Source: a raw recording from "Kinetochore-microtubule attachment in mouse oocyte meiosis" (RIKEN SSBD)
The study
The authors ask how the stability of attachments between kinetochores and spindle microtubules is regulated in space and time during meiosis I in mouse oocytes, looking at Aurora B/C kinase, PP2A-B56 phosphatase, BubR1 and Cdk1.

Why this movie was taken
It is one of a set of oocytes expressing mEGFP-BubR1, either wild type or a mutant (the archive names 3A), made to compare these forms. Which form this oocyte had is not recorded, and the meaning of "CAD" in the file name is not explained. Left panel: confocal fluorescence, maximum projection of 17 planes 1.5 µm apart; green is mEGFP-BubR1, magenta is H2B-mCherry (chromosomes). Right panel: transmitted light, middle plane only. Field 30 µm, 0.068 µm per pixel. 64 frames, about 15 min apart, 0 to 943.6 min; 17 are missing and black. The stage at the first frame and any treatment are not recorded. Whole-field jumps are probably re-centring of the microscope. Images are smoothed, gamma 0.8, with one fixed contrast per channel, so a weak channel can show mostly background; bleaching is uncorrected. Projection hides depth. Nobody chose the recording for what it shows, so it may be uneventful.

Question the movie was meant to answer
Where is mEGFP-BubR1 relative to the chromosomes over time, and how do the chromosomes behave in an oocyte expressing it?

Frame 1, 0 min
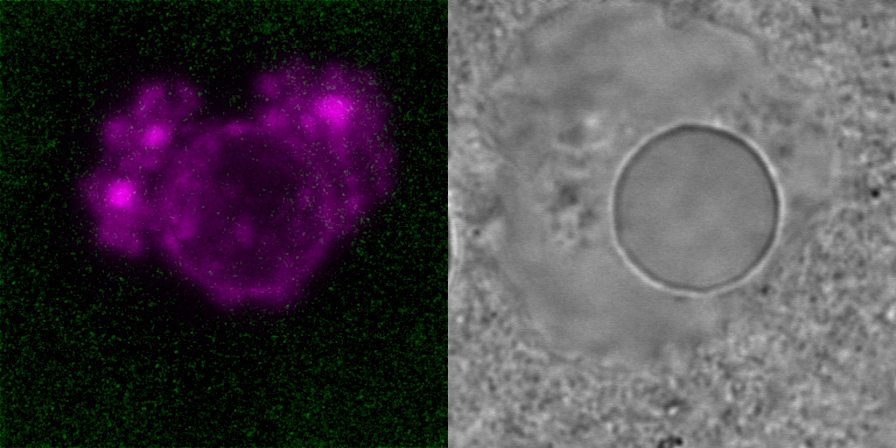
This mouse oocyte is still in prophase I arrest, or at most just leaving it: the germinal vesicle, its large nucleus, persists as a smooth territory within granular cytoplasm and holds a sharply outlined nucleolus about 11 µm across. H2B-mCherry shows chromatin wrapped around the nucleolus as a rim, with clumps to either side and a few brighter foci, probably clustered pericentromeric heterochromatin. This surrounded-nucleolus arrangement is typical of fully grown oocytes competent to resume meiosis.

On resumption, rising Cdk1 activity normally breaks down the nuclear envelope, the bivalents condense, and a spindle without centrosomes assembles around them. Kinetochores then capture microtubules, often wrongly at first. Aurora B/C phosphorylation destabilises attachments; PP2A-B56, recruited to kinetochores largely through BubR1, opposes it, so stable attachments accumulate. BubR1 also serves the spindle checkpoint, which restrains anaphase. The experiment asks where this BubR1 form goes, and whether chromosomes align and segregate with it.

mEGFP-BubR1 has no detectable chromosomal foci yet. Its signal is near noise but seems slightly sparser in the nucleus than in the cytoplasm, as expected if an intact envelope excludes it, though expression may simply still be low. Nothing here distinguishes wild type from mutant.

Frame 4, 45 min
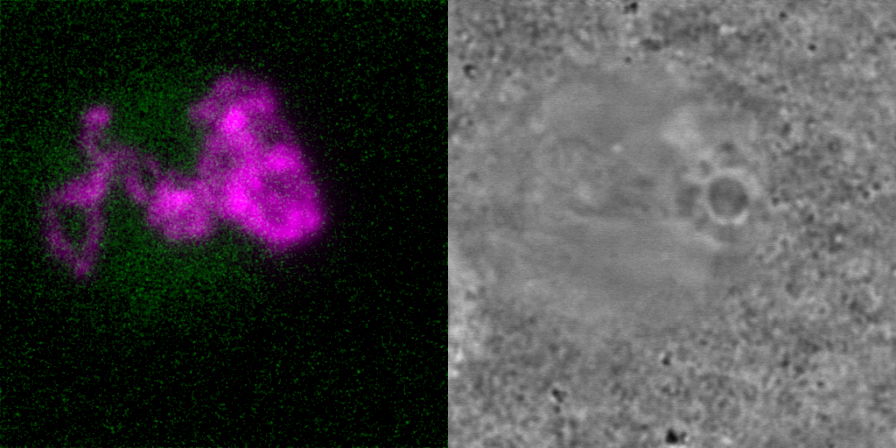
The oocyte has resumed meiosis I: between 30 and 45 min the germinal vesicle very probably broke down. At 30 min the nucleus still had a clear edge and an intact nucleolus. Now the nucleolus has shrunk to a remnant about 3 µm across and the nuclear boundary has blurred. Rising Cdk1 activity, not measured here, would phosphorylate lamina, pore and nucleolar proteins and so drive this disassembly.

As its scaffold dissolves, the chromatin rim collapses into brighter, denser clumps around the remnant, with looped strands extending to one side. This fits condensing bivalents, though they cannot yet be told apart.

mEGFP-BubR1 now fills the former nuclear territory and is stronger there than in the surrounding cytoplasm, supporting the idea that the envelope had excluded it. The organelle-poor space may simply hold more soluble protein, or nuclear components may be retaining it. Some signal overlaps the chromatin, but no discrete kinetochore foci are resolved.

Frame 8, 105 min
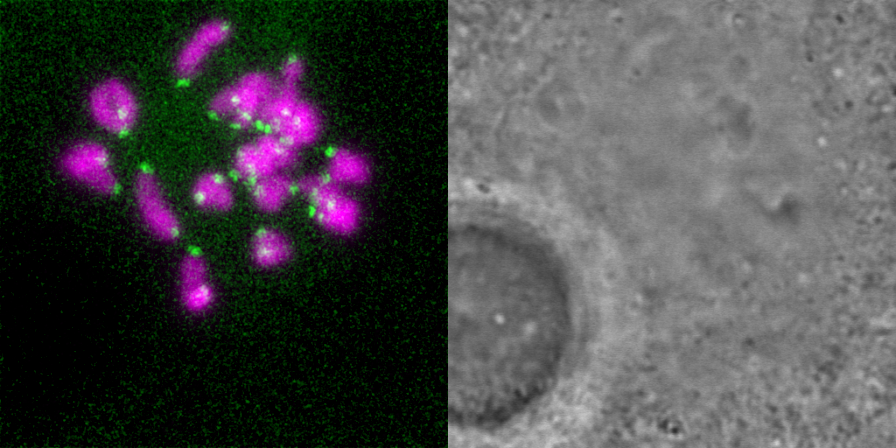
The oocyte is now in early prometaphase I, about an hour after envelope breakdown. The nucleolar remnant is gone, and the condensing chromatin has resolved into compact bodies, with some still overlapping; 20 bivalents are expected. They are scattered, partly around a chromosome-free centre, with no metaphase plate. A ball of microtubules probably fills that centre, but microtubules are unlabelled.

mEGFP-BubR1 has concentrated into discrete foci on the chromosomes. Several elongated bivalents carry foci at opposite ends, the pattern expected of paired homologues' kinetochores, since mouse centromeres lie near chromosome ends. Foci about 5 µm apart on one bivalent need not mean tension, as crossover position also sets bivalent length.

Kinetochore recruitment is expected while attachments are immature: BubR1 supports the checkpoint and can bring PP2A-B56. It does not reveal the form, because a mutant unable to bind the phosphatase could still localise.

A smooth, round inclusion beside the chromosomes excludes mEGFP-BubR1; it may be an oil droplet from microinjection.

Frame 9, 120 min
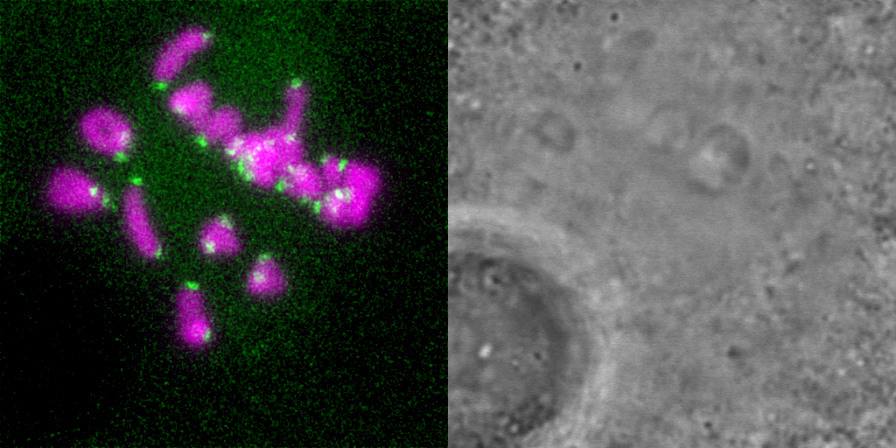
The bivalents appear to be sorting onto the outside of a central territory, as expected when a microtubule ball pushes chromosome arms outward in early prometaphase. Most movement is in the crowded group: overlapping bivalents have rearranged from a broad cluster into a narrower oblique band, with two bodies now more distinct at one end. The opposite side has mainly shifted together with the droplet, so those bivalents may have moved little within the cell. The space between the two sides is clearer.

Many mEGFP-BubR1 foci face this central space, with the H2B-mCherry-marked arms behind them. Such inward-facing kinetochores characterise the prometaphase belt described in other mouse oocytes, where lateral microtubule contacts are common. This arrangement is incomplete: one rod extends outward with a focus at its tip, and no aligned plate has formed.

The foci persist without clear loss, consistent with attachments still being immature, although they do not measure checkpoint activity or microtubule attachment directly.

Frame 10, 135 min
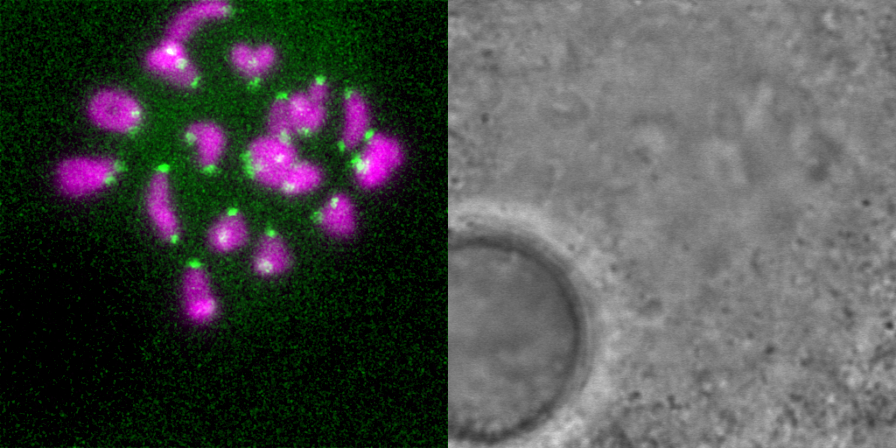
The bivalents are dispersing over the assembling spindle as prometaphase I proceeds. The crowded oblique band has opened within 15 min into mostly individual bivalents, though one overlapping knot remains. The bivalents beside the droplet have kept nearly the same spacing, so the rearrangement was mainly local. That argues against rotation of the whole group, although projection could hide some of it. Expansion of the microtubule ball and motor-driven sliding along its surface could both separate them.

The outward-arm arrangement is clearer: several peripheral bivalents now point one or both mEGFP-BubR1 foci inward. It is not a clean ring, since a bent bivalent with a focus at each tip lies within the formerly clear centre, perhaps above or below the ball.

mEGFP-BubR1 remains at many visible kinetochores with no obvious decline. Its foci stand out at the ends of separated bivalents, probably paired homologous kinetochores. Their varied orientations and the lack of a plate show that biorientation on a common axis has not been reached.

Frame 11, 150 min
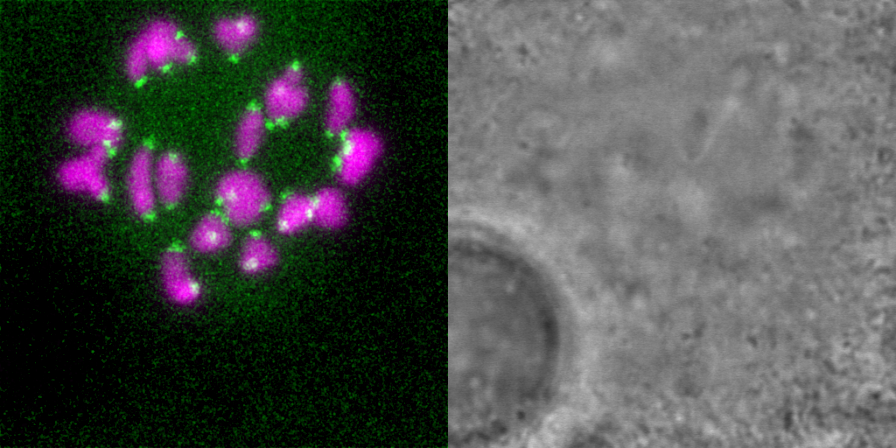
The bivalents continue to spread and reorient on the assembling spindle, and a few may be starting to stretch along a shared axis. The last overlapping knot has largely loosened, leaving a clear rod and several rounder bodies around a new chromosome-free space. What is probably the bent bivalent from the centre is now straight, with mEGFP-BubR1 at both tips, beside an already extended rod.

Four elongated bivalents now lie roughly parallel. Opposing microtubule pulls on homologous kinetochores could straighten and align them, but lateral contact with a microtubule array could too. Without labelled microtubules or a measure of tension, this is only a hint of early biorientation.

Elsewhere the belt-like arrangement has strengthened: the outward-reaching rod has folded into a compact peripheral group, with most of its foci facing inward. No plate has formed, and kinetochore mEGFP-BubR1 shows no obvious loss, even on the straight rods, as expected while most attachments remain immature.

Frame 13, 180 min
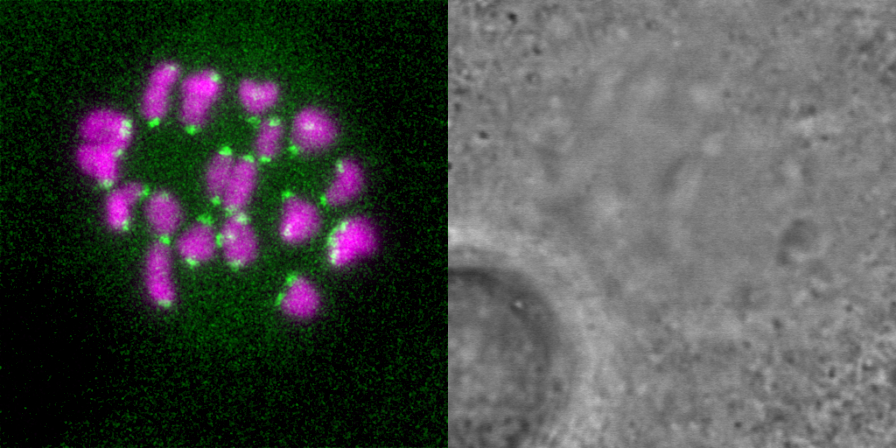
The bivalents are still being turned individually on the prometaphase spindle, but a shared orientation is slowly building rather than fading. Across the whole set their edges run increasingly parallel between 150 and 180 min, around nearly the same direction as the first aligned rods, which modestly strengthens the earlier hint that a spindle axis is emerging. It does not prove opposing attachments.

Some bivalents go against the trend: by 180 min the two parallel rods near the droplet have become a short, bent body and a rounder one, so they lost that alignment or tilted in depth. Transient or lateral microtubule contacts would explain such reversals.

Elsewhere, the peripheral group opposite the droplet separated by 165 min into bivalents that now appear as two rods, each with one mEGFP-BubR1 focus facing inward and one outward. A large rounded body in the middle became elongated and now lies beside another rod.

The whole set has drawn in by roughly 10%, perhaps as the chromosome belt tightens, though reorientation could contribute. No plate has formed. mEGFP-BubR1 remains at kinetochores without obvious loss, including on the rods, as expected about 2.5 hours after envelope breakdown, when attachments are typically still being corrected.

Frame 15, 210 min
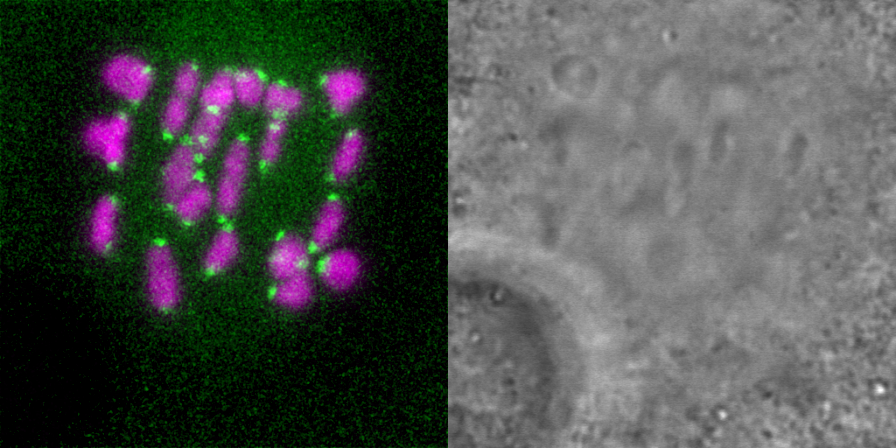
The bivalents are now turning onto a shared axis and stretching, the best sign so far that the microtubule ball is becoming a bipolar spindle. About ten now appear as rods, most tilted the same way with mEGFP-BubR1 at opposite ends; the direction matches the one that was already emerging by 180 min. A slender rod near the edge, probably the same bivalent as before, has lengthened from about 4 to 5 µm between foci and has a slight waist; a central one now spans nearly 6 µm. Opposing poleward pulls on homologous kinetochores, resisted by the crossovers and cohesin that join them, would explain this, although tilting into the imaging plane could also lengthen rods.

Alignment has not followed: the bivalents remain spread along the axis as well as across it, and some rounder ones away from the droplet still have foci on one side. mEGFP-BubR1 persists even on stretched bivalents, so any tension has not visibly removed it.

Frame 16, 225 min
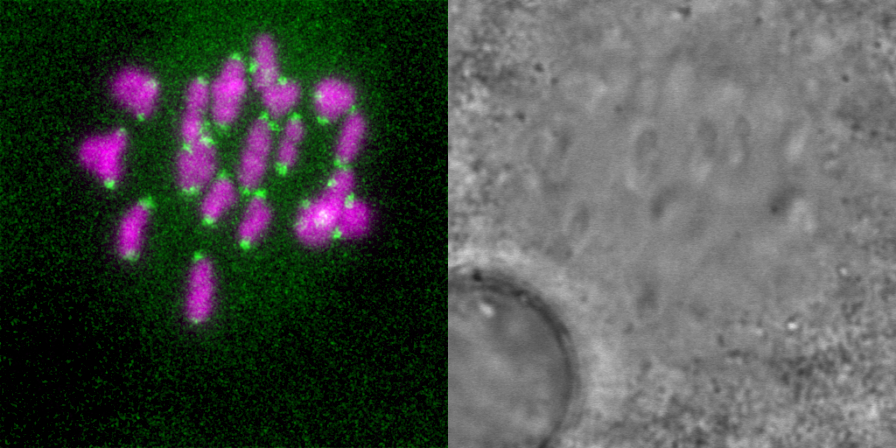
The bivalents are starting to gather toward the middle of the forming spindle, but one by one rather than as a plate. The clearest mover is the rounder cluster away from the droplet: it advanced about 2 µm along the axis relative to the central rods, and its members now overlap. Several rods kept their tilt, which argues against simple rotation. Motor-driven sliding along microtubules, possibly helped by newly formed opposing attachments, could cause this, although depth is hidden.

The rod nearest the droplet lagged, its gap from its neighbour growing from roughly 4.5 to 6 µm. It still has mEGFP-BubR1 at both ends, so end-to-end orientation alone does not place a bivalent at the equator.

Stretching has not progressed: the long central rod shortened slightly, to about 5 µm between foci, from fluctuating pull or tilt. Rounded peripheral bivalents still face both foci inward. Kinetochore mEGFP-BubR1 persists without clear loss.

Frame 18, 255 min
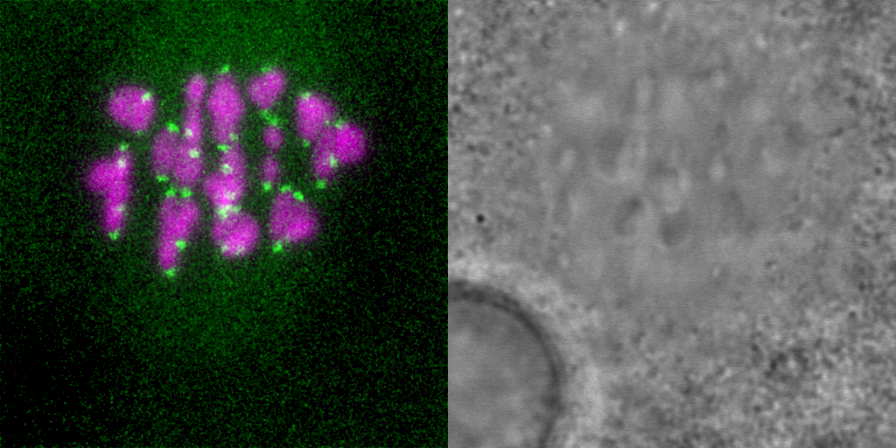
The bivalents are congressing: the set is flattening along the spindle axis toward a loose equatorial band. In 30 min it shortened from roughly 19 to 14 µm along the axis, mostly by 240 min, while its width stayed near 19 µm. This directional narrowing suggests sorting toward the equator, although tilt could contribute. The lagging rod near the droplet very probably rejoined its neighbours, and the overlapping cluster away from the droplet opened out. Microtubule sliding of bivalents and early opposing attachments could both drive this.

Many rods now run more nearly parallel. The slender waisted bivalent looks like two small bodies in line, with mEGFP-BubR1 at their outer ends, about 3.5 µm apart before and 4.4 µm now. Homologues pulled apart around a remaining distal crossover would explain this; actual separation cannot be excluded.

A true plate has not formed: bivalents remain staggered, and some rounded peripheral ones still have inward-facing foci. Kinetochore mEGFP-BubR1 persists, so congression has begun without obvious loss of it.

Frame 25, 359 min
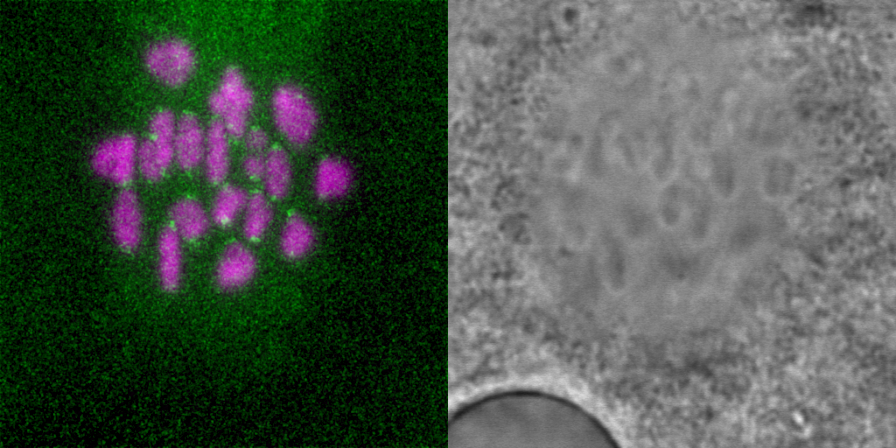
The oocyte's kinetochores have gradually shed most of their mEGFP-BubR1, while the bivalents stay loosely spread along the spindle axis. Compared with 150–180 min, the foci had fallen to roughly two-thirds by 285 min, half by 315 min and a third by 344 min, with little further change now. Diffuse signal around the chromosomes rose slightly meanwhile, so bleaching or falling expression is an unlikely cause. More than five hours after envelope breakdown, BubR1 normally declines as attachments stabilise and checkpoint signalling falls. Neither was measured, and in other mouse oocytes BubR1 can support attachments and the checkpoint without being localised to kinetochores (PMC7072534).

The band of 255 min stayed near 14 µm along the axis until about 315 min, then loosened to about 16 µm, with one rounded bivalent well beyond the rest, away from the droplet. Part of this may be tilt: in the single transmitted-light plane, bivalents toward opposite ends of the axis show opposite contrast, probably because they lie at different depths. Many rods remain parallel, suggesting biorientation without a tight plate.

Homologues have not visibly segregated. The two-part bivalent stayed about 2 µm between centres, supporting a persisting crossover link over actual separation.

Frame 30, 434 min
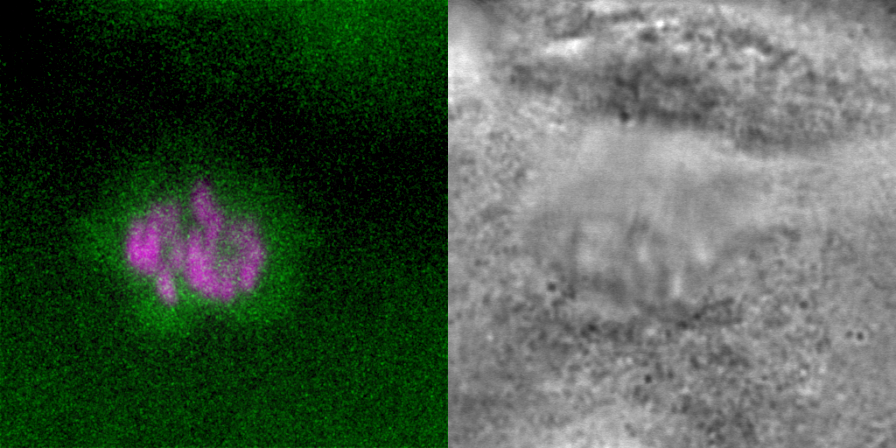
The oocyte has entered anaphase I, and homologues have separated. At 404 min the bivalents still spanned about 15 µm along the axis in projection, and their kinetochores still held roughly a quarter of the peak mEGFP-BubR1. By 419 min two chromosome groups of similar size lay about 15 µm apart along that axis, with essentially no foci left: the last kinetochore BubR1 went as homologues parted. Separase cleavage of arm cohesin after APC/C activation normally drives this step. The largely coherent split supports biorientation of most bivalents, and the two-part bivalent stayed intact until then. Anaphase about 6.3 hours after envelope breakdown came without a tight plate in view; tilt could exaggerate the spread, and the mouse oocyte checkpoint responds only weakly to a few misaligned chromosomes (PMC3898714).

One chromosome trailed the group farther from the cortex, but overlap prevents counting or ruling out aneuploidy. The other group lay close beneath the cortex.

By 434 min the visible set has compacted into a clump roughly 9 µm wide, without a visible nucleus, bathed in diffuse mEGFP-BubR1. The dark gap and boundary beyond it suggest polar body formation; the clump is probably the oocyte's set, its sister set out of view.

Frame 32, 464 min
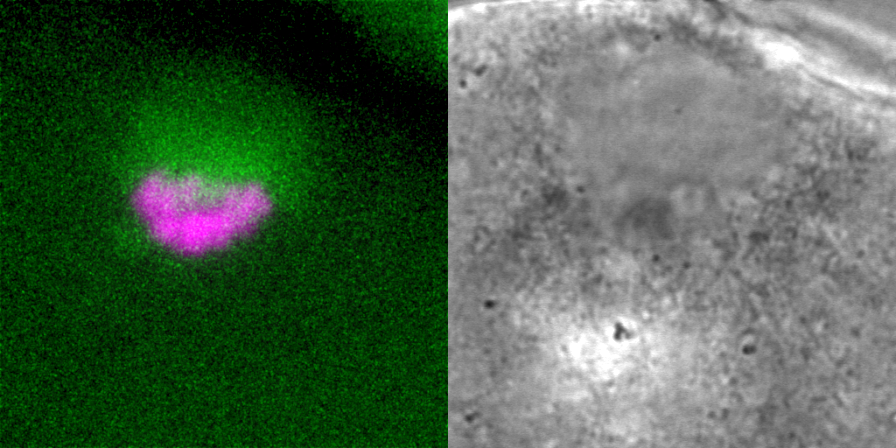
The oocyte has very probably completed polar body extrusion and is passing from telophase I toward meiosis II. At 449 min a second chromatin group was visible beyond the dark gap, about 23 µm away in mEGFP-BubR1-containing cytoplasm. This supports the earlier reading that the central clump is the oocyte's own set and the other belongs to the polar body, now out of view.

The retained chromosomes have packed together. Distinct strands at 434 min fused by 449 min into a dense mass, about 9 µm wide but only 5.6 µm deep instead of 8.5, which now curves like a cup toward the cortex. Some flattening could be a change of tilt. No nucleus is visible, as expected when Cdk1 activity dips only partly between divisions.

Diffuse mEGFP-BubR1 has become one-sided, filling a granule-free dome between chromosomes and cortex. This is probably residual central spindle, or the meiosis II spindle starting to form. No kinetochore foci have returned.

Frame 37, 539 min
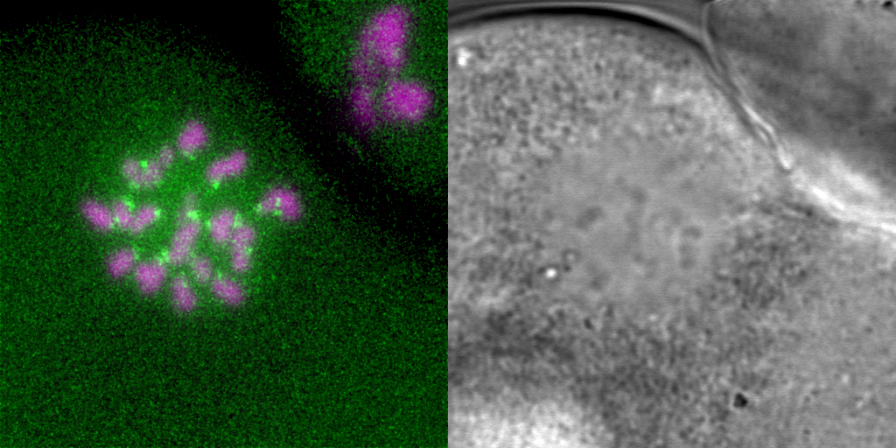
The oocyte has entered prometaphase II, without forming a visible nucleus. The cup of packed chromosomes opened by 494 min into a roughly 9 µm shell carrying a few faint mEGFP-BubR1 foci. By 509 min it had broken into separate bodies with strong foci. The shell suggests the chromosomes were spreading over a new microtubule ball, which favours the earlier reading of the dome as the starting meiosis II spindle. Rising Cdk1 activity probably drove kinetochore reassembly.

By 539 min the chromosomes span about 15 by 13 µm. Most appear as short bodies, presumably dyads, and many peripheral ones point their foci inward and arms outward, as in meiosis I. Returning BubR1 fits kinetochores that must make new attachments, now to biorient sister chromatids. Foci look somewhat weaker than at 509 min, but no plate has formed. Overlap prevents a reliable count of the expected 20.

The polar body is now clearly separated by membrane; its chromatin remains in coarse clumps without evident BubR1 foci, confirming extrusion.

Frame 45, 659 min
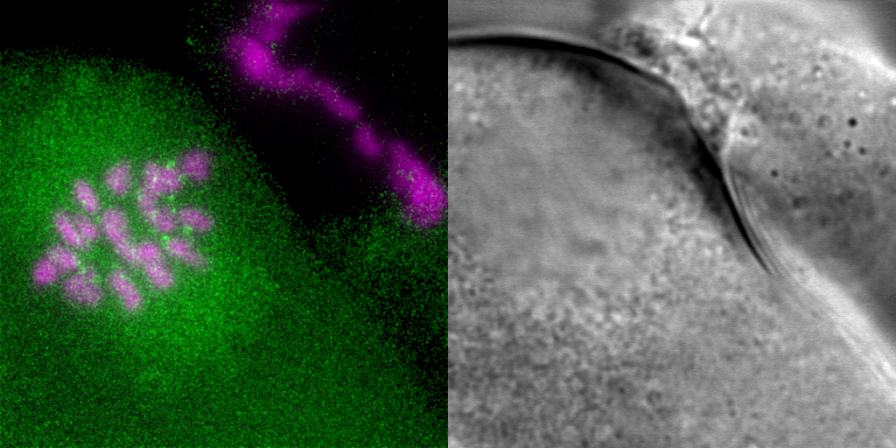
The oocyte has built a bipolar meiosis II spindle and is congressing its dyads. Diffuse mEGFP-BubR1 around them was still a nearly round territory at 539 min, about 13 by 11 µm. By 599 min it was a barrel roughly 20 by 12 µm, and the open shell of dyads had flattened into a band about 15 by 7 µm across its middle. The barrel probably marks the spindle, though organelle exclusion could enrich soluble protein there. It then swung by about 25° between 614 and 644 min and another 20° by 659 min, leaving the inferred axis nearly parallel to the cortex beside the polar body, perhaps through forces from actin or microtubules.

Congression has since stalled: the dyads are staggered across about 14 by 9 µm, without a tight plate. Kinetochore mEGFP-BubR1 has fallen to roughly half its 539 min level but persists at some dyads while the diffuse pool stays high, fitting mixed stable and immature attachments better than bleaching.

The polar body's chromatin had stretched into a beaded strand by 599 min. mEGFP-BubR1 around it had by then fallen by about 40% and was nearly gone by 644 min, while H2B-mCherry hardly changed. A BubR1-containing lobe beside the strand remained at 659 min, so fragmentation or shape change is as plausible as leakage from degeneration.

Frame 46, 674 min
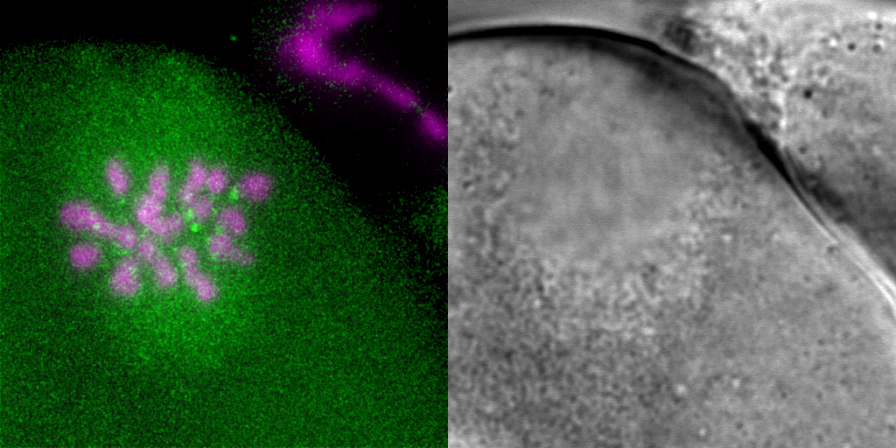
The oocyte's meiosis II spindle is still reorienting while its dyads remain uncongressed. The band of dyads and the two diffuse mEGFP-BubR1 lobes flanking it have both turned by roughly 25°, while the cortex and polar-body chromatin tilted only slightly, in the opposite sense. The spindle therefore probably turned within the cell. Its inferred axis now lies oblique to the cortex beside the polar body, so the nearly parallel position in the last note was not a settled one. Imbalanced cortical actin or microtubule forces could swing it, though some tilt in depth may add to the effect.

The set still covers about 14 by 9 µm. Several outer dyads point radially, so many sister pairs are probably not yet bioriented on a shared axis. Most show no clear mEGFP-BubR1 foci, but two or three bright ones stand out toward the polar-body side. These may mark kinetochores with missing or unstable attachments, which would favour mixed attachment states over uniform bleaching.

